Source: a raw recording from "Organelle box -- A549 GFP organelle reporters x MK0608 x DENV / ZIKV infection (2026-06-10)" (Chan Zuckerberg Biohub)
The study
Live A549 human lung adenocarcinoma cells carry one GFP organelle marker and one mCherry virus reporter. Wells combine infection (dengue, Zika or none) with MK-0608, an inhibitor of viral genome replication, or its solvent DMSO. The collection lets organelles and reporter be compared across these conditions.

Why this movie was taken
It is one of 9 fields of the uninfected, DMSO (vehicle) control with this marker. Fields of one well may overlap and are not independent replicates. Top left: GFP-G3BP1, a stress granule marker (maximum projection, perhaps not the cells' whole depth). Top right: label-free phase, one plane. Bottom left: mCherry pAL40, a dengue infection sensor; from general knowledge, such sensors are anchored in the endoplasmic reticulum and enter the nucleus once the viral protease cuts them. Bottom right: merge, GFP green, mCherry magenta. Spinning-disk confocal, 0.352 µm per pixel. Only 4 frames, at 0, 6, 12 and 18 h after the first; cells can move, divide or detach unseen between them. Contrast is fixed, gamma 0.7; bright parts can saturate. No correction for bleaching, drift or focus. Nobody chose this field for what it shows.

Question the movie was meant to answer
Without virus or drug, how are G3BP1 and the sensor distributed in the cells, and does either, or the cell layer, change over 18 h?

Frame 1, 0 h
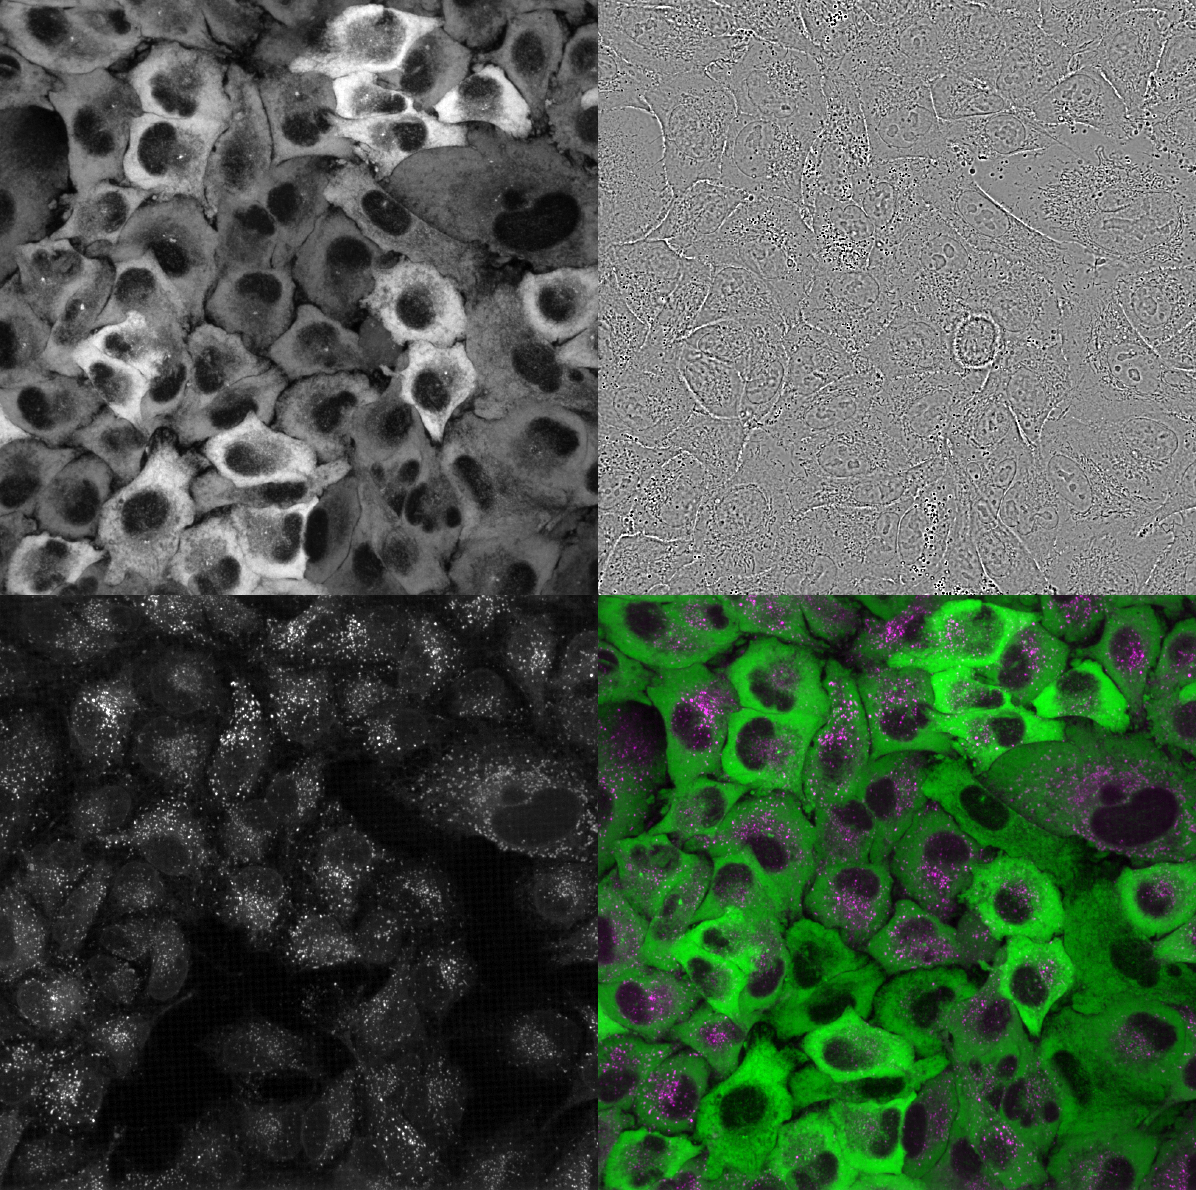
These A549 lung epithelial cells form a nearly confluent sheet, carrying GFP-G3BP1 to read translational stress and pAL40 to read dengue protease activity. G3BP1 is an RNA-binding protein that normally stays dispersed in the cytoplasm. When translation initiation stalls and free mRNA accumulates, it condenses with that mRNA into stress granules. With no virus or drug, this well tests how steady both reporters stay in growing cells.

The cells now look unstressed: G3BP1 fills the cytoplasm smoothly and is largely excluded from nuclei. Some cells hold one or two tiny bright G3BP1 spots beside the nucleus, too sparse for a typical stress granule response; their identity is unclear. Total G3BP1 differs several-fold between neighbours, probably from uneven transgene expression.

The sensor is not concentrated in nuclei, as expected without viral protease. A faint haze does lie over most nuclei, typically about four-fifths as strong as in the surrounding cytoplasm, so real nuclear entry would have to rise above that baseline. Much of the sensor sits in puncta around the nucleus. Because mCherry stays fluorescent in acidic, protease-rich lysosomes [PMC3931630], these may be lysosomes, or else aggregates. Some G3BP1-positive cells show almost no sensor, so they could not report cleavage.

Ploidy probably varies too, since some cells are giant and one has several nuclear lobes or nuclei. One rounded cell, dim for G3BP1, could be dividing, dying or loosely attached.

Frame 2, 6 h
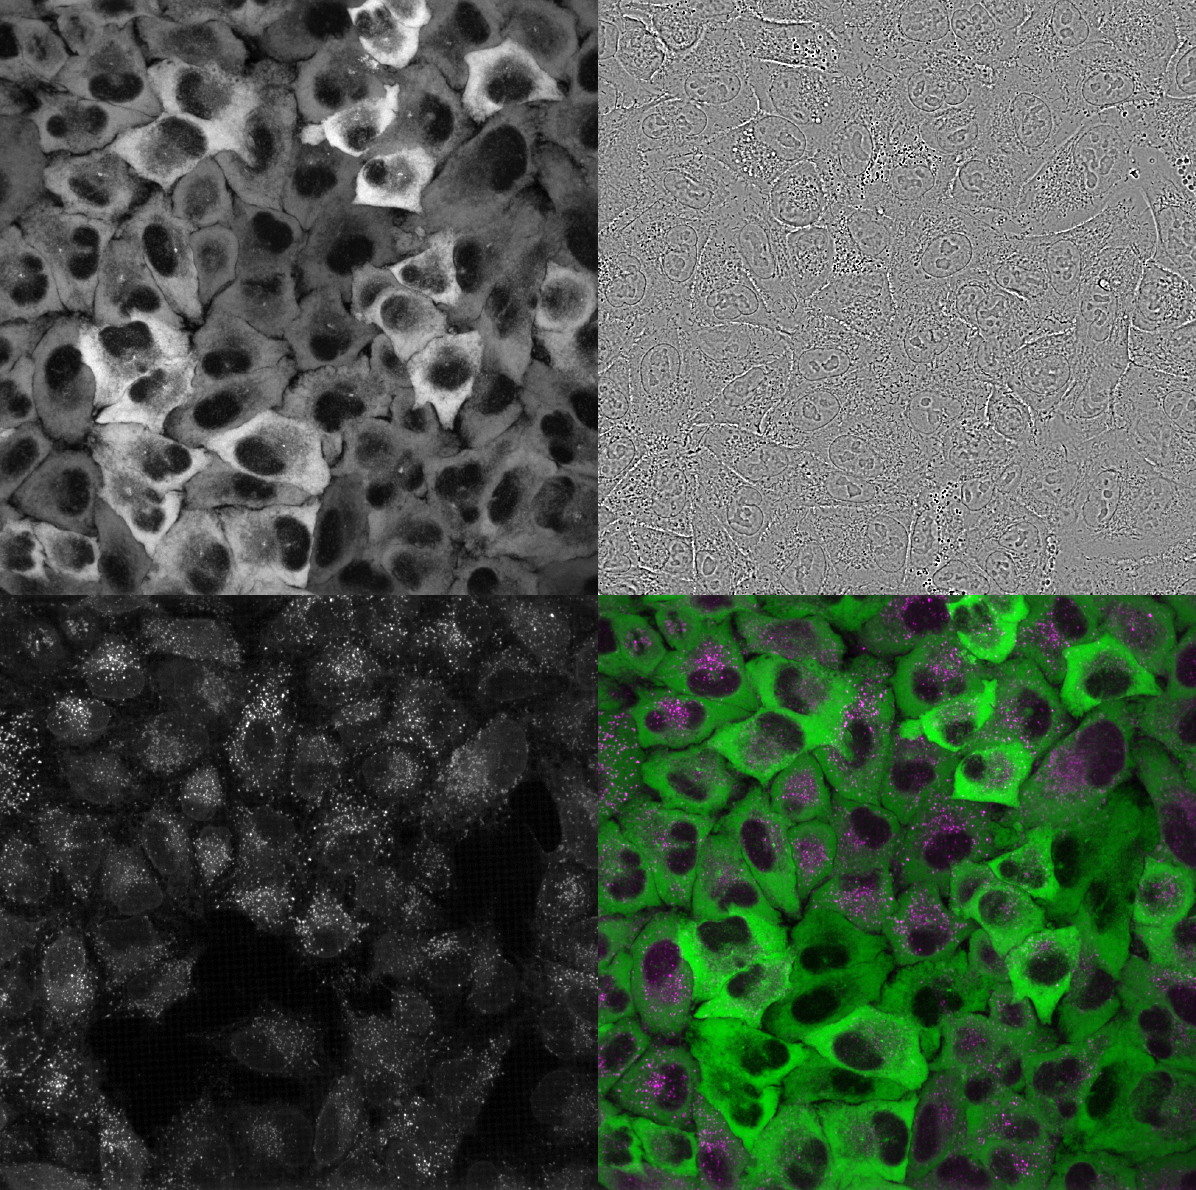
The sheet keeps growing and rearranging without a stress response. One strongly G3BP1-positive, sensor-poor cell with a single large nucleus has been replaced by two adjoining cells of similar brightness, also sensor-poor. They are probably its daughters, although mitosis itself was not caught. G3BP1 is still smooth in the cytoplasm and largely excluded from nuclei, with only occasional tiny bright spots, so there is no sign that translation has stalled broadly. Cells shift and change neighbours while contacts stay nearly continuous.

The giant cell appears to have moved and become more compact. Its nucleus, a bean about 32 µm long with a small separate lobe at 0 h, is now an oval about 23 µm long with no lobe. It may have been reshaped as the cell drew in, but a different cell in its place cannot be excluded.

The rounded cell has gone. Smaller cells now lie nearby, so it may have divided and respread, but detachment or unrelated movement is also possible. Elsewhere, two small adjoining cells show weak nuclear exclusion of G3BP1. They may be recent daughters whose taller cytoplasm overlies the nucleus in projection.

The sensor remains mostly perinuclear and punctate, without clear nuclear accumulation, as expected without viral protease. The probable daughters share their predecessor's lack of sensor, suggesting stable differences in transgene expression passed to clonal relatives rather than brief fluctuations.

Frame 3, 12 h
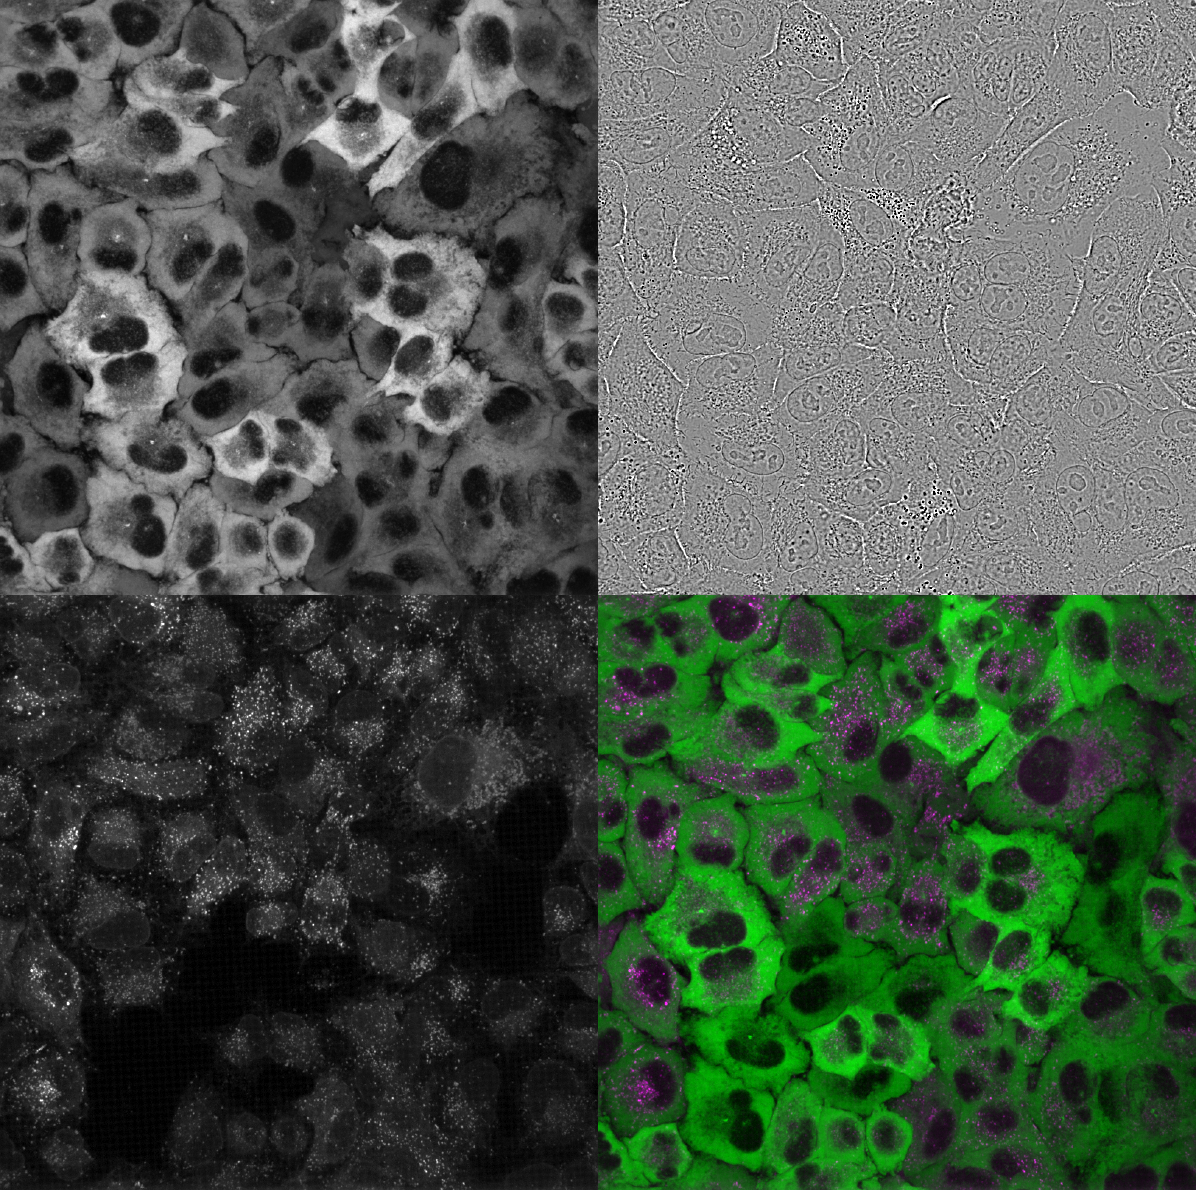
The sheet is still proliferating without a stress response. One strongly G3BP1-positive cell has been replaced by two smaller, adjoining cells of similar G3BP1 brightness and weak sensor signal. Just beside them, a second such cell has been replaced by two small, compact cells, again with weak sensor. Both pairs are probably daughters, although mitosis itself was not caught. Such inheritance would explain why expression levels cluster among neighbours, and the sensor-poor patches persist.

Another bright cell holds two close nuclei with no clear boundary between them. Its sensor puncta gather in a single cluster beside both nuclei, as expected if they share one cytoplasm, so it is probably binucleate, though it could be newly divided. Two bright cells lay near this place at 6 h, so its origin is unclear.

The giant cell has spread again, so if it is the same cell its earlier compaction was reversible. Its sensor is granular to mesh-like beside the nucleus, where phase shows densely packed vesicles, so it may lie in ER or cytoplasm squeezed between them. The haze over its nucleus is as strong as at 6 h and within the range of other sensor-positive nuclei, so it gives no sign of cleavage. Elsewhere the sensor stays punctate and perinuclear.

G3BP1 remains diffuse, with only rare spots. A rough, two-lobed mass with weak, even G3BP1, no dark nucleus and sensor puncta could be a dying cell, or one dividing.

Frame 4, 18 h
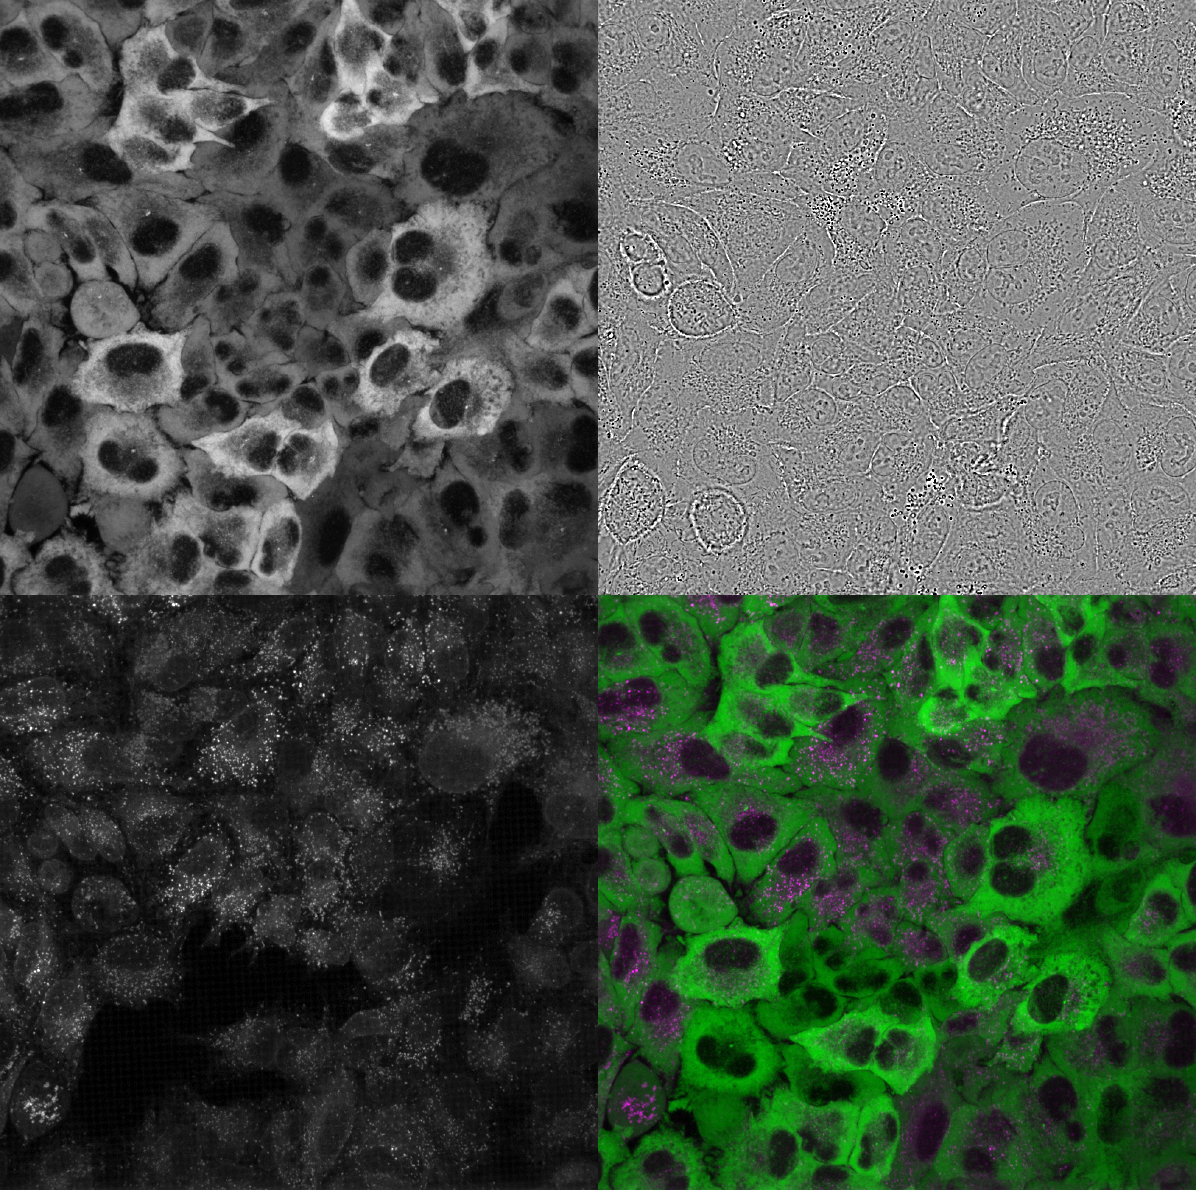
Several cells have rounded up, probably mainly for mitosis, while the sheet as a whole remains unstressed. In three large ones, each about 20 to 28 µm across, G3BP1 fills the cell evenly with no dark nucleus, as expected once the nuclear envelope breaks down. In the brightest for G3BP1, sensor puncta skirt a central clear area, which could be the chromosomes, although DNA is unlabelled. Two small round cells touching beside it, each about 12 to 14 µm across, could be daughters finishing division. Another of the large ones is dim for G3BP1 and holds coarse sensor clumps. A flat cell at the same place at 12 h, with an intact nucleus, was already dim and clumpy, so neither trait points to death. The third lies in a sensor-poor patch and has almost no sensor.

The bright cell with two close nuclei still has no boundary between them and keeps a single sensor cluster, which favours true binucleation over recent division. Two other bright cells have pitted cytoplasm, probably vesicles or droplets excluding G3BP1, the opposite of stress granules. Elsewhere a ragged G3BP1-positive fragment with no nucleus may be remnants of a dead cell or a folded cell edge.

Non-rounded cells keep G3BP1 diffuse with rare spots, and the sensor stays mostly punctate, with no nuclear accumulation. Sensor-poor patches persist, with small cells now crowding one. Over 18 h, division and movement reshape the sheet. Average G3BP1 signal has drifted down by about 17%, in small steps at every interval, while the sensor's changed by only about 3%. Bleaching or lower reporter expression could cause that; distribution, the readout of stress, has not changed.

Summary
Uninfected A549 cells maintain a proliferating, shifting epithelial sheet in which translation shows no sign of broad arrest. G3BP1 would be expected to condense with stalled mRNA during stress. Instead it stays diffuse in the cytoplasm and mostly excluded from nuclei at 0, 6, 12 and 18 h, with only a few dozen small bright spots in the whole field at any time. The pAL40 sensor, with no dengue protease to cut it, stays mainly perinuclear and punctate, over a faint haze that also covers nuclei.

At 0 h the sheet is nearly confluent, with one rounded cell that is gone by 6 h, its fate unseen. Strongly G3BP1-positive cells are replaced by adjoining pairs, probably daughters, once by 6 h and twice by 12 h. The giant cell, if it is the same one throughout, compacts at 6 h and has spread again by 12 h. By 18 h several cells are rounded. Three large ones have even G3BP1 and no dark nucleus, as in mitosis, and two small touching ones may be daughters. Expression differs widely between cells, and sensor-poor patches persist throughout.

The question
The movie answers this largely for distribution. All four frames show diffuse cytoplasmic G3BP1 without a stress granule response, and a mostly punctate sensor that does not accumulate in nuclei: signal over nuclei stays at about 0.7 to 0.8 of that around them. A dengue-infected field with the same marker shows that both responses would be seen, with hundreds of bright G3BP1 spots by 18 h and, by 12 h, nuclear sensor typically about three times the surroundings. The sheet changes through movement and probable division in every interval, but stays nearly continuous.

One level does change. Average G3BP1 signal falls by about 17% over 18 h, while the sensor's falls by only about 3%.

Six-hour gaps would miss transient granules, most mitoses and the fates of rounded cells. Sensor-poor cells cannot report cleavage. One field also cannot represent the whole condition, or show that vehicle is harmless, without an untreated comparison.

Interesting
1. G3BP1 signal falls at every step, and by 16 to 20% in two other fields of this well. It falls by only 1 to 4% in two uninfected MK-0608 fields and rises slightly in one dengue field. The fall is clear; its cause is not. Bleaching alone should affect all wells similarly if exposures match, so crowding, lower expression or focus may contribute, and one well per condition cannot blame the solvent. Replicate wells, an untreated well and measured bleaching would test it.

2. Much of the sensor is punctate rather than ER-like. In the dengue field, puncta remain around nuclei even after sensor has filled them, so these puncta are probably a pool the protease does not release. Lysosomal delivery of mCherry or aggregation are guesses. LysoTracker, ER markers and lysosome inhibition would distinguish them, while sorting and regrowing sensor-poor cells would test whether their low expression is heritable.

3. A bright cell keeps two close nuclei without a visible boundary, and one shared sensor cluster, at 12 and 18 h; other nuclei look giant or lobed. Failed cytokinesis or fusion could explain this. Binucleation is fairly likely, its origin unknown. Membrane and DNA labels with imaging every few minutes would show it.

